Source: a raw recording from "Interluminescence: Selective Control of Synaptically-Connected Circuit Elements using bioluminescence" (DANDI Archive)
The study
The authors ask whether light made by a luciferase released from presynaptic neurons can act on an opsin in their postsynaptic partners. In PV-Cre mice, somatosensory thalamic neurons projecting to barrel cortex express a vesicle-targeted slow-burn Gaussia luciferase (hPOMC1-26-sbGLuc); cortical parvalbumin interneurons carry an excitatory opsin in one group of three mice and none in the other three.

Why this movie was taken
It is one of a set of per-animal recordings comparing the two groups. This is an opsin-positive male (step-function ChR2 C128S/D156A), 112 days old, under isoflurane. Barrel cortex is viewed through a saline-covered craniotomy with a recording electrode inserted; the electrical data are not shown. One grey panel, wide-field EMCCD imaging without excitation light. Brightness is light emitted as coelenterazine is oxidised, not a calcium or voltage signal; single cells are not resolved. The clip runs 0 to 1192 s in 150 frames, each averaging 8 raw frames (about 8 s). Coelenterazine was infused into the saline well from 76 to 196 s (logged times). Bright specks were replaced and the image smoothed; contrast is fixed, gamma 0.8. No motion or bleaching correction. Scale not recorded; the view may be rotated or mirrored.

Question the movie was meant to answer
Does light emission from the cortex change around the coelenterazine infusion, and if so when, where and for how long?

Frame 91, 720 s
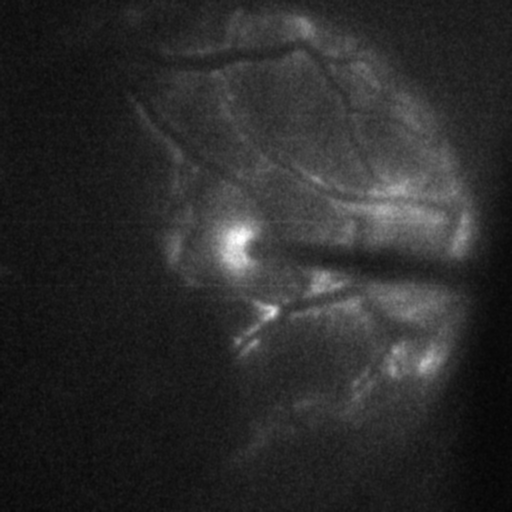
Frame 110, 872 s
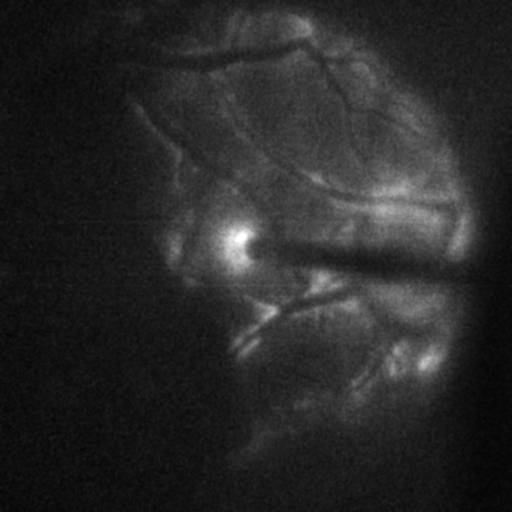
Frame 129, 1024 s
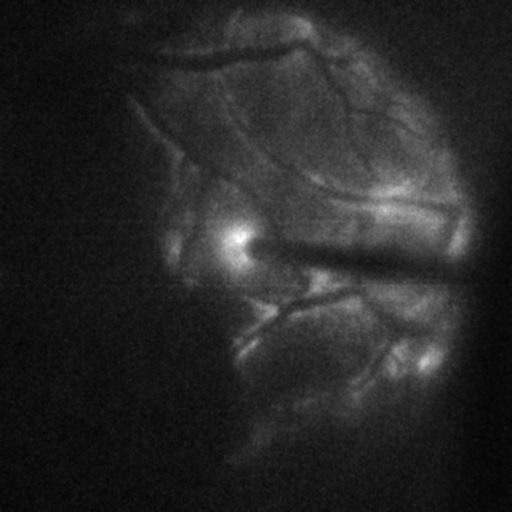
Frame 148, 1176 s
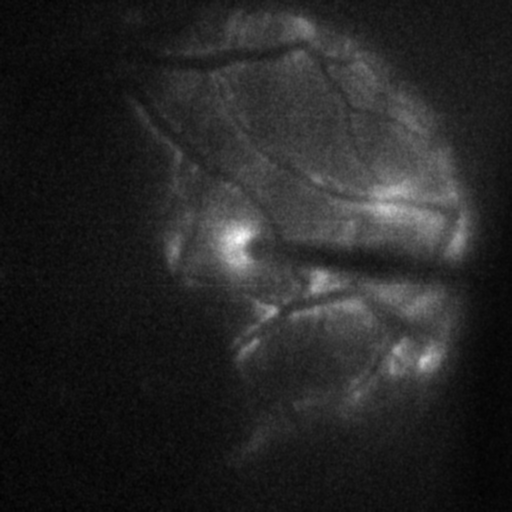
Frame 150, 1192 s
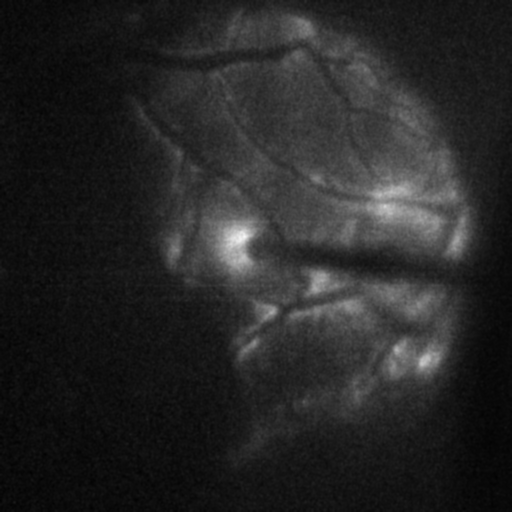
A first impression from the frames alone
Perivascular cortex brightens late while almost every other source fades or stays flat. From about 608 s to 1192 s the bands beside this vessel become brighter and resolve into a fan of fine bright and dark spokes. Over the same period the tip focus and fork spot run down and nearby parenchyma is flat (earlier notes put the gain at about a fifth). Infusion ended at 196 s, so supply through the well does not predict a gain this late. Possible causes, all inference: coelenterazine still diffusing or moving along the perivascular space into enzyme-rich cortex; new luciferase secreted there by thalamic terminals; or a local rise in oxygen, which this reaction consumes, so vessel-hugging light could partly map oxygen. This is the one late signal that simple substrate exhaustion does not explain.

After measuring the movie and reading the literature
A patch of cortex brightens late astride a vessel
After a light-producing chemical is washed onto a mouse's brain, most of the glow fades, but a patch about 0.2 mm wide crossed by a blood vessel slowly brightens by about 15-19% over ten minutes; other late-brightening spots occur in this animal and in all four others opened, so nothing special about this vessel is needed, and the cause is untested.

No test of cause could be run: there is no record of substrate, enzyme, blood or oxygen. The proposed link to vessels was tested and mostly failed, below 0.05 in 1 of 5 animals after brightness adjustment.

The gain itself is real. Beside one surface vessel, two flank cores reach a minimum near 600 s, more than six minutes after infusion ended, then climb about 15% by 1192 s. A box on the centre gains 18.7% after non-rigid registration. Drift after 600 s is at most 0.4 px, too small given the local gradients, and a sharpening model trained on the surroundings predicts a small loss. The shaft, the area outside the rim, the electrode-tip focus and the fork spot all fall. Averaging raw frames cannot make a ten-minute rise, although the flat projection hides depth.

The description needs narrowing. This is a compact patch, about 185 by 170 um, crossed by the vessel. The same flank further right is flat and tissue just beneath loses 14%. The fan of spokes gained almost no light; most of its clarity came earlier, as haze cleared. Net light within 50 px changes by 0.2%.

Nor is it the one late signal. Choosing rising regions on odd frames and measuring on even frames confirms 16 of 21 here and 3/5, 18/20, 4/5 and 2/2 in the four other animals, three without opsin. Timing differs: none rise here at 440-600 s, when another animal's do.

The best explanation, inferred, is a fading diffuse glow over tissue patches still receiving coelenterazine. Against it, the rise steepens late instead of levelling off, and brightness does not generally predict which places rise. The main rival is optical unmasking. The vessel does narrow at the end, but the upper flank had gained 51 of its 73 counts by 960 s, before that narrowing and before most of the brightening of the vessel track. Narrowing may add to the end; other optical changes remain open. Oxygen and fresh secretion cannot be tested.

The source passages read describe one averaged circle beside the electrode; the figure could not be viewed. The nearest opened paper, PMC11213259, shows coelenterazine light delayed by slow delivery in choroid plexus. What is left as new is late focal gain in cortex amid fading light. Searches found no report of it. For users of luminescence-driven opsins it is a modest caution: one region need not represent light elsewhere.

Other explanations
1. Optical unmasking (about 15%): changed blood volume, fluid film or tissue position lets more light out. For: vessel narrows late at x 385-400 (8.5 px at 960 s -> 7.5 px at 1160 s), vessel track brightens, net box balance near zero. Against: by 960 s the upper flank had already gained 51 of its 73 counts (409 -> 460 -> 482) while the track had gained only 17 of 52 (316 -> 333 -> 368) and width had hardly changed (8.84 -> 8.51 px). So narrowing may contribute to the last 200 s only; other optical changes were not measurable. 
2. Perivascular delivery along this vessel (about 8%): patch straddles the vessel, but gain does not run along it, and the vessel link is absent after brightness adjustment here (p=0.40). 
3. More vesicular secretion by thalamic terminals (about 5%): not testable here; foci rise in 3 of 3 opsin-negative animals, so opsin drive is not needed. 
4. Local oxygen rise (about 4%): possible chemically; luminescence reports cortical oxygen elsewhere (review PMC12221400); no oxygen data. 
5. Drift, focus, spill or camera artefact (about 3%): tested above. About 5% is left for causes not listed.

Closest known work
Nearest opened: PMC11213259 (passages). Coelenterazine light in choroid plexus depends on delivery route: ICV light spreads in a pattern consistent with coelenterazine diffusion; IP light peaks after 2000 to >4000 s with local sub-peaks in time. Same: late light set by slow substrate arrival. Differs: choroid plexus, luminopsin, other routes. Left as new: late gain in some cortical foci while surrounding light fades, after topical coelenterazine with a secreted luciferase (5 animals). 
PMC8752598 (opened, passages): same dataset; only the electrode-side circle is described. 
PMC12175009 (opened, passages): systemic h-coelenterazine, brain light peaks at 60-120 s then decays; no late focal rise seen in the passages. 
PMC9223597 (opened): tracers on exposed cortex collect around penetrating vessels; 4.4 kD dextran plateaued within 30 min. Fluorescence, no enzyme. 
PMC12221400 (review, opened, passages): GeNL luminescence reports cortical oxygen, hypoxic pockets nearer venules; loss of light, not slow gain. 
PMC8352970, PMC11291892 (not opened; abstracts): perivascular transport.

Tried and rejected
Rigid and non-rigid registration (gain persists). Sharpening regression (does not reproduce gain). Camera gain or common offset (shaft and background fall). Vessel narrowing as sole cause (flank gain comes first). Vessel-distance test: pixels 6-10 px from detected vessels most often rise here (14%), but not beyond chance after brightness adjustment. Noise selection of rising regions: 43 of 53 hold on held-out frames, 10 do not reach 3%. Limits: automatic vessel detection misses vessels and marks some edges; values come from 8-bit display data converted back to counts; dark baseline for other3 and other4 is approximate, so their percentages are too. Not possible here: a second dose, histology, reflectance or oxygen imaging, thalamic silencing; the sixth animal was not available.

